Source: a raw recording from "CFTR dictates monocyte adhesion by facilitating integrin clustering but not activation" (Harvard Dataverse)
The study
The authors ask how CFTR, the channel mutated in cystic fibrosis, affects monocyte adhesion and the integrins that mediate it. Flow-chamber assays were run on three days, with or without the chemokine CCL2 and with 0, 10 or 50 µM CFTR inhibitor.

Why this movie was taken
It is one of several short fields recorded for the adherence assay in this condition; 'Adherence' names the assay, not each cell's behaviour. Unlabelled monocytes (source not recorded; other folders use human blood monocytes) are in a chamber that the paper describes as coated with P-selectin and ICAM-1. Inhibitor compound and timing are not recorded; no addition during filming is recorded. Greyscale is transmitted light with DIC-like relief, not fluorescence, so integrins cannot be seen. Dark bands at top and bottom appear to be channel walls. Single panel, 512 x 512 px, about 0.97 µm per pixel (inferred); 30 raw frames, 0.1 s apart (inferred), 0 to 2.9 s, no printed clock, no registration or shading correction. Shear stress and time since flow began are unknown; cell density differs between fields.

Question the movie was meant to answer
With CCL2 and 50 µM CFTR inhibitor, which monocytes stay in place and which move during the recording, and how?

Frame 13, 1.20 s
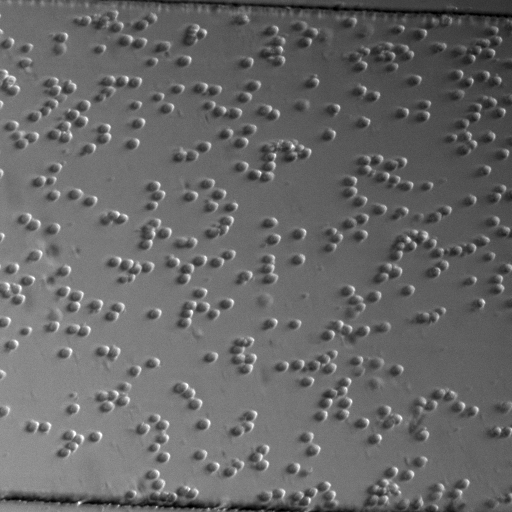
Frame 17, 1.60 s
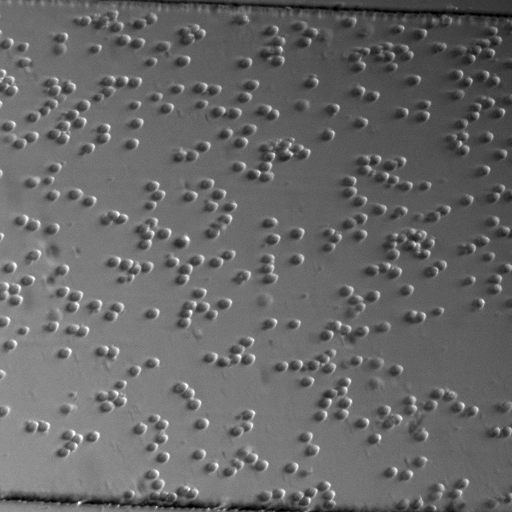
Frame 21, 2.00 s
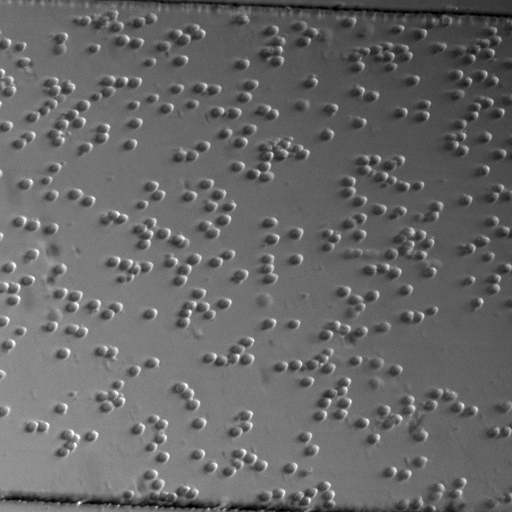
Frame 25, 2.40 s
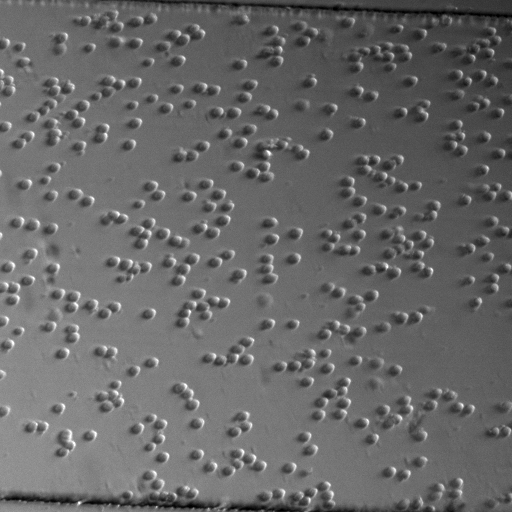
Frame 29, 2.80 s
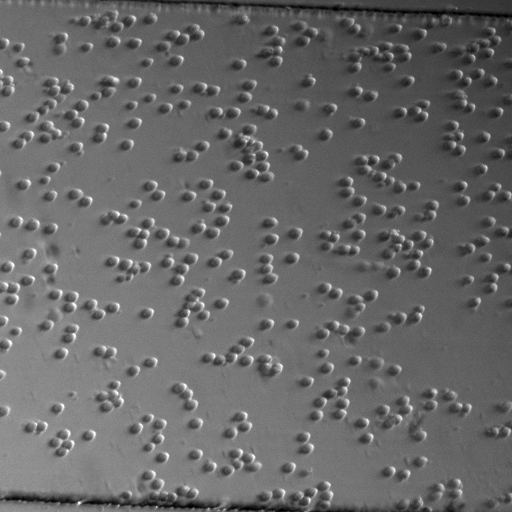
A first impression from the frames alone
One monocyte appears to roll slowly over its neighbour and come down on the downstream side. The pair lies side by side until about 1.3 s, merges into one bright, tall-looking outline at about 1.5-1.9 s, and separates again from about 2.0-2.2 s. After separation, one cell sits near the original place of the downstream partner and the other lies about one diameter further downstream. This fits the upstream cell passing over a nearly fixed partner, swapping their order. The passage lasts roughly half a second, far slower than the jumps of free cells, so transient cell-cell bonds (PSGL-1-L-selectin is a candidate) may brake it. The notes mention overlaps but not this traverse. It would mean that a held monocyte can act as a rolling surface as well as an obstacle. A collinear push, with both cells shifting one place downstream, is the main alternative, because identities are lost during the overlap.

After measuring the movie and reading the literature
One monocyte passes over its held neighbour
In one pair of held monocytes, the upstream cell slipped forward, passed over a neighbour that hardly moved and ended on its downstream side; what slowed it, the floor or the neighbour, was not tested.

First the limit: this is one event in one pair, in one of six movies, and the brake on the moving cell was not tested.

Held monocytes in this chamber creep, slip and collide. The first reader thought one had moved slowly over its neighbour. The pair lies at about (185,243), just upstream of a small cluster. Until frame 14 the two creep together about 10 px apart, a dim cell downstream and a bright one upstream. Over frames 14-16 the bright cell slips about 5 px. By frames 17-18 the fitted centres are 2-5 px apart in outlines 15 px wide, the bright edge climbs from 185 to about 246 and the dark side deepens. Adding relief suggests stacking. From frame 18 the bright cell emerges downstream and reaches x 170, while the dim cell stays at 181.

A push could give a similar ending, so identity is the crux. Brightness reverses sides in 12 of 12 frames tested, though only narrowly at frame 18, and frames 15-17 were not tested. In three clean control pairs the brightness ratio stayed stable; five other candidate pairs could not be used. The kymograph shows an edge crossing a static rim. Against this, the fitted partner jumps 2 px upstream, a bias from overlap. I put the swap at about 92%.

Projection matters: the film has no depth, so overlap is seen but 'over' is inferred. Single raw frames were used without time averaging, but each exposure blurs fast motion, and the 3-s excerpt ends with the cells still touching. Rotation is invisible, so 'rolls' is unproven.

What slowed the cell? Thirteen solitary cells in four of six movies slip and then slow with no neighbour, so a neighbour's grip is not needed for this kind of motion. Tether breaks cause similar jumps in neutrophils (PMC4928115). Yet 12 of those 13 covered more of their distance in the first two frames than this cell did (41%). The solitary set was chosen for early jumps, so the comparison is biased, but it leaves room for resistance from the partner, by bonds or by simple obstruction. Floor attachment leads only narrowly, at about 45%.

No clean repeat appeared in five other movies, but my detector is insensitive to this event, and the crowded long film hides identities. No link to CFTR inhibition or CCL2 follows.

The source paper could not be opened; its abstract does not cover this. The nearest opened work, PMC6527602, already reports monocytes tethering to and rolling on adherent leukocytes. What remains is one example of a held cell changing places with its neighbour. A side view with L-selectin or PSGL-1 blockade would test the brake.

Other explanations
1. Transient cell-cell bonds, such as L-selectin-PSGL-1, brake the cell. For: contact is never lost; the crossing is slower than 12 of 13 solitary slips in its first two frames; such bonds act between monocytes (PMC6527602). Against: slips slow without any neighbour. Untested. About 28%.

2. Passive obstruction or flow shielding by the partner, no bonds. For: also explains the drawn-out start. Against: nothing here separates it from rival 1. About 27%.

3. Collinear push with no swap. For: the 2-px upstream shift of the fitted partner, and untested frames 15-17; amplitude is not a true label. Against: amplitude reverses sides in 12 of 12 frames tested and is stable in 3 clean control pairs; the kymograph shows a crossing. About 5%.

4. Sideways bypass with little stacking. For: another pair in this movie does it, and the moving cell is about 4 px to one side at frame 18. Against: centres 2-5 px apart, reliefs add. About 5%.

5. One defocused cell. Against: two cells fit throughout. Under 2%.

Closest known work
PMC6527602 (passages opened), nearest: review stating that L-selectin/PSGL-1 in trans supports monocyte secondary tethering and rolling on adherent leukocytes, citing Lim et al. 1998 J Immunol 161:2501 (original not opened). Same: a monocyte meeting an adherent leukocyte under flow. Differs: there a bystander leukocyte interacts with already adherent ones; here an already held cell crosses its partner. What is left as new is only this single order swap.

PMC4928115 (passages opened): neutrophils on P-selectin make microjumps when a tether breaks, first-frame displacement 1.7 times the next. Same: slip then slowing. Differs: neutrophils, labelled tethers, no neighbour crossed.

PMC8230032 (abstract only): leukocyte tethers about 20 um long.

PMC13685610 (passages opened): same group, actin cortex and integrin clustering; the passages read do not describe this event.

PMC3281875 (abstract only): side-view flow around adherent leukocytes.

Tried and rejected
- Pair at (430,272): wrong timing, no merged outline.
- Threshold area of the pair: outlines fused with neighbours.
- First bright-spot detector: dominated by shading.
- Second detector: local ratio rises to 1.51-1.56 at the pair, but its limits omit the pair from the final list.
- My first reading that the traverse matched a solitary slip in time course: weakened by the wider comparison, which shows the traverse is more drawn out.
- Control pairs for the brightness label: 4 of 8 fits rejected, 1 more collapsed.
- Automatic search for order swaps: not attempted; identities are lost in clusters.

